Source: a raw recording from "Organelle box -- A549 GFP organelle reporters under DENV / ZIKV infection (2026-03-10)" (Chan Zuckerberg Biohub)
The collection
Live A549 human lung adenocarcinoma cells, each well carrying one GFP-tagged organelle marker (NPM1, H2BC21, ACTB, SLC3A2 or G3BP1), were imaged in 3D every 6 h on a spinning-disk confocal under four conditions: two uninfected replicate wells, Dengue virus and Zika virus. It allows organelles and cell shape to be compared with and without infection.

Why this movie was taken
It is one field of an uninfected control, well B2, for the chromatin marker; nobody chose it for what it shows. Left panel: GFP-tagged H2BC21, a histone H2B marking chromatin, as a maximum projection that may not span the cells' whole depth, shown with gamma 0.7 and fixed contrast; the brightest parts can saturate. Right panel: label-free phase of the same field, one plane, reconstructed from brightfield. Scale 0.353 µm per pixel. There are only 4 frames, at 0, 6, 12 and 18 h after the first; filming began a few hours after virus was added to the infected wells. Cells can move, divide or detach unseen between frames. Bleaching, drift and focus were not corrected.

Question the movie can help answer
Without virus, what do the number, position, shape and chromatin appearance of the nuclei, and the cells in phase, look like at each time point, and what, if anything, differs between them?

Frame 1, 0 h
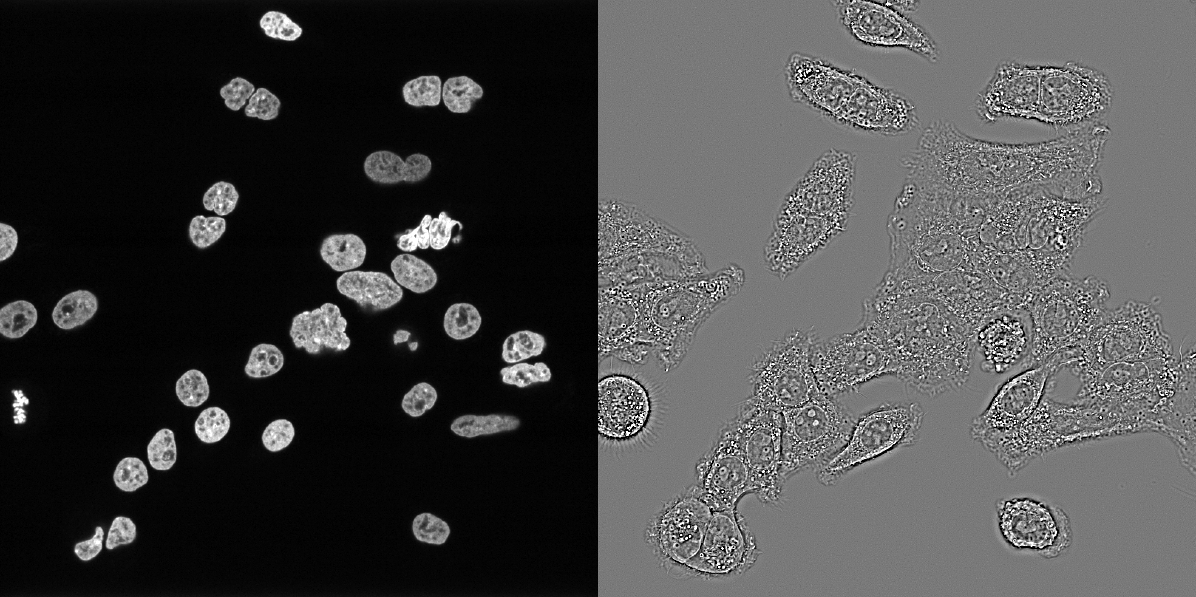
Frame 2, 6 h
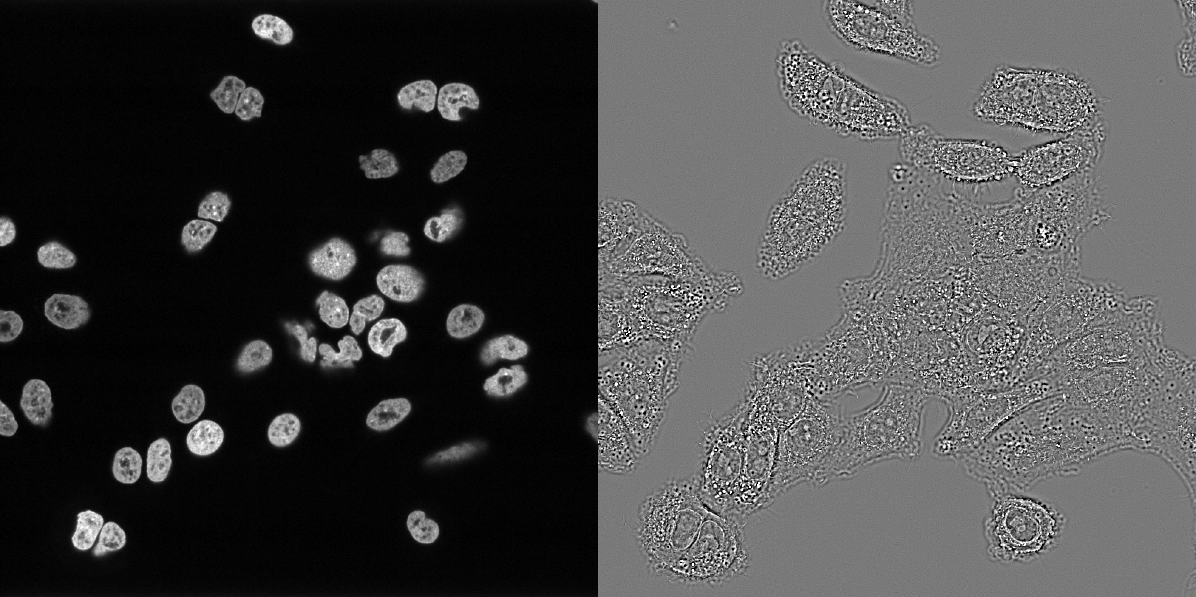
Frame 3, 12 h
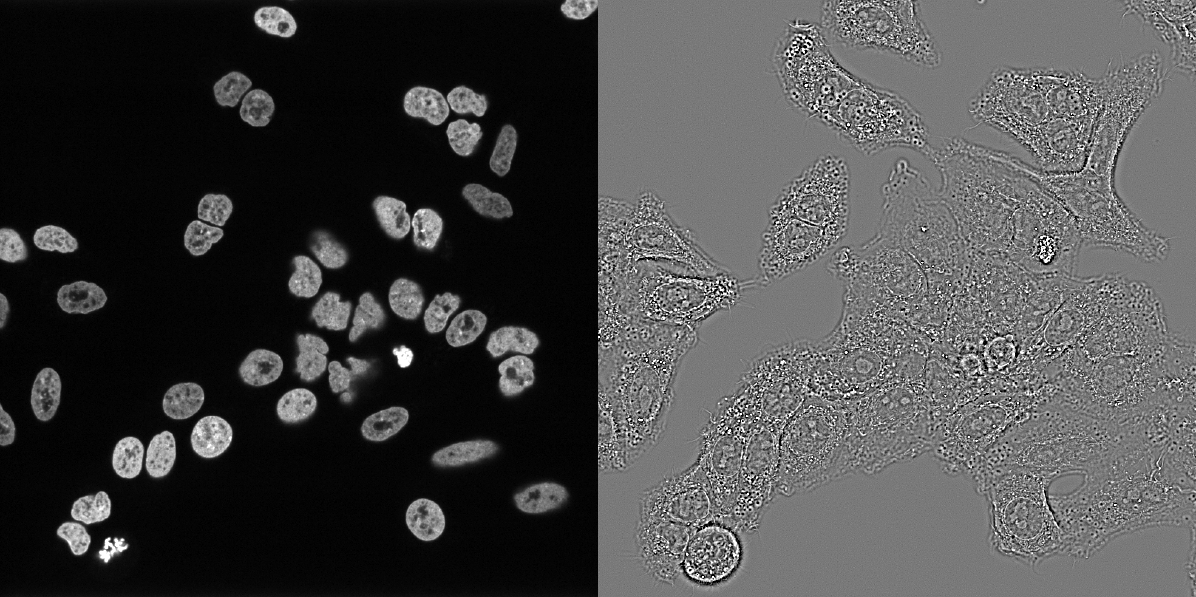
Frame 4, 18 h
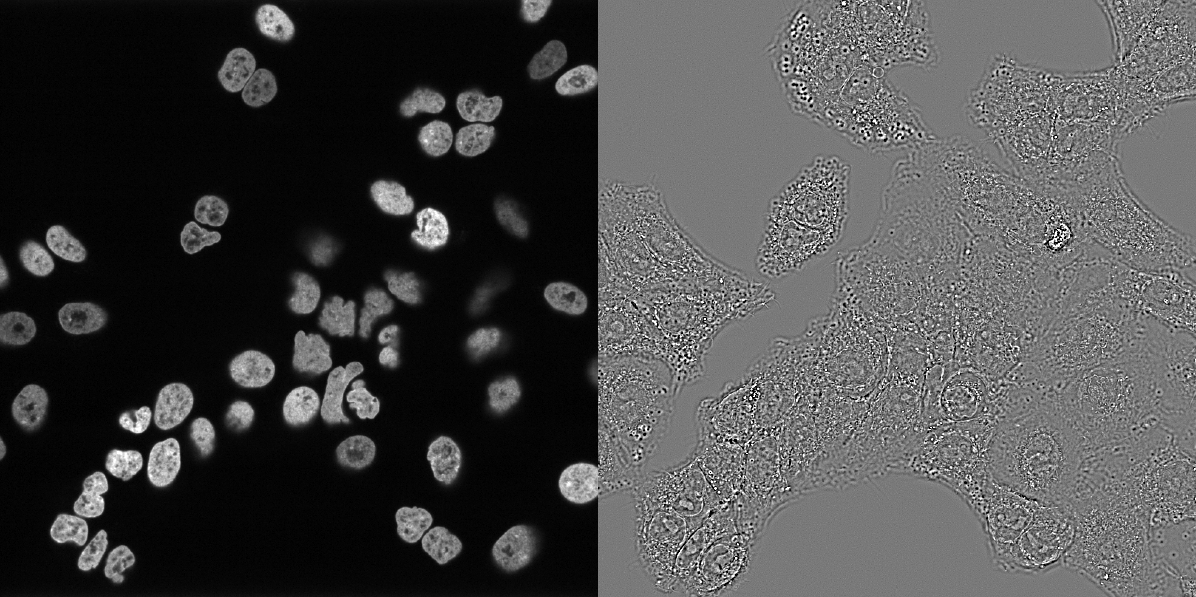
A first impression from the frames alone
Similar misshapen nuclei persist as a local cluster and may share a lineage or a cytoplasm. Seen: bent or notched nuclei lie close together at 6 h. At 12 and 18 h four or more irregular nuclei remain neighbours, with similar intensity, fine even texture and weak nucleolar holes, while most nuclei elsewhere are smooth ovals. A very large lobed nucleus occupied this area at 0 h. Known: faulty segregation can give lobed nuclei and micronuclei, and nuclei in multinucleate cells are often deformed. Inference: the shared look suggests descent from one abnormal cell, or several nuclei in one giant cytoplasm, since phase resolves few borders here. Crowding, tilt or a cell lying on top could instead deform unrelated neighbours.

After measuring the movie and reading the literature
Misshapen nuclei cluster; shared origin unproven
In one uninfected dish of lung cancer cells, a group of dented and lobed nuclei stays together for 12 hours, but images six hours apart cannot show whether they share a mother or a cell, and the simplest reading is daughters of two or more neighbouring cells.

Whether these nuclei share a mother or a cytoplasm cannot be tested here: frames are six hours apart, no membrane is labelled, phase shows no dependable borders, and only a projection is available. Those tests come first because the first reader's interpretation rests on them.

What is seen is narrower. In the centre of one uninfected field, dented and lobed nuclei are present from 6 h and lie together at 12 and 18 h. Three can be followed from 12 to 18 h with little movement. The group is larger than shuffling predicts at a loose shape threshold (6 and 7 nuclei, p=0.002 and 0.027) but not at a stricter one, and neighbour autocorrelation is not significant. Groups of four or more appear in 3 of 5 other movies, two of them uninfected, where they do not last to the next frame. The nuclei are not dim. Their texture is even, partly because focus is softer, though matched for sharpness they remain at the low end.

At 0 h two large nuclei, one lobed and one smooth, lay here; by 6 h four smaller ones did. Least movement gives each mother two daughters, but one founder with three daughters costs almost the same. H2B sums lean towards two mothers, weakly. A third, smooth neighbour probably added a notched nucleus by 12 h. I therefore favour two or more mothers, at about 55%. No division was filmed, and overlap in the projection could imitate one.

The lasting irregularity is unexplained. Equally crowded nuclei elsewhere are more convex at 12 h (p=0.03), not clearly at 18 h (p=0.13), and crowded and sparse places elsewhere have similar shares of irregular nuclei. One bent nucleus at 18 h rests against a round cell.

I also asked whether lobing passes to daughters. All 3 lobed mothers I picked had daughters still lobed at 18 h, against smoother daughters of 5 smooth mothers (p=0.036). This does not survive: it is absent at 12 h, becomes p=0.18 when a doubtful object is dropped and the left-out smooth mothers are added, and the unselected test of 37 candidates gave p=0.11.

The nearest paper opened, PMC13378562, describes wrinkled giant nuclei and wrinkled newborn nuclei; density-linked wrinkling is also known. The record has no paper. This is an ordinary kind of irregularity, grouped in one field, with its origin open.

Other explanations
(1) One abnormal founder: costs only 6 px more than the best assignment; against, the vanished smooth nucleus then keeps one daughter with 0.41 of its H2B. About 17%.
(2) One giant cytoplasm: phase shows no dependable border at any frame; not testable here. About 10% for the whole group.
(3) Crowding or an overlying cell alone: one bent nucleus at 18 h lies against a round cell in phase, so local indentation is likely there. In the four other movies with usable late frames irregularity is about as common in crowded as in sparse places (31% of 13 v 29% of 51 at 12 h; 44% of 18 v 35% of 48 at 18 h), and solidity v neighbour count is rho -0.09 overall (p=0.02), -0.075 in the 5 others (p=0.08). Weak but not zero. About 15% as sole cause.
(4) Overlap in the projection or soft focus: cannot be removed without the z-stack. It can weaken nucleolar holes, merge nuclei and blur edges; recurring sharp lobes in 3 tracked nuclei argue against it as the whole story.
(5) Ordinary newborn irregularity: daughters of smooth mothers elsewhere are also dented at 6 h, so the 6 h look is not special.

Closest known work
Nearest, opened (passages): PMC13378562. Giant polyploid cancer nuclei have an intrinsically hyperwrinkled lamina; it also states that newly formed daughter nuclei have wrinkled excess lamina that smooths as cells spread. Same: large lobed nuclei, crumpled newborn nuclei. Differs: ovarian cells, lamina stain, no daughters of wrinkled nuclei tracked in the passages read. What is left as new: only an untested hint that lobing persists in daughters of lobed A549 nuclei.
Also opened (passages): PMC10308086, excess lamina area permits deformed shapes, a model; PMC13650492, wrinkles rise with density in MCF10A, little in RPE1; PMC8035210, fate of newborn cells with induced nuclear atypia, about proliferation; PMC6199859, polynucleated giant A549 cells after staurosporine, not in untreated cultures.
Not opened, abstract only: PMC13761373, blebs mostly form within 12 h of mitosis, some long-lived; PMC4773363, one-to-four division; PMC10322708, heritable transcriptional defects from micronuclei and bridges.

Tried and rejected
Dimness: not found. Moran clustering of shape: not significant in main frames 2-4, though six other frames reach p<0.05, so the test can detect it. Group size: significant at one solidity threshold, not at the other. My earlier statement that no other movie has a group of four was an impression by eye and is wrong: 3 of 5 do. Crowding: weak. Mother-daughter shape over 37 candidates: p=0.11; some are tracking errors, for instance the automatic daughters of the main lobed nucleus; frame-to-frame shape of one nucleus gives rho 0.65, n=289, so the shape measure does carry signal. H2B sum as DNA content: too variable (IQR 0.70-1.02). Dengue 5 last frame is dim and left out of daughter and crowding comparisons. The first run of a check stopped before its crowding test, which was rerun as a check.

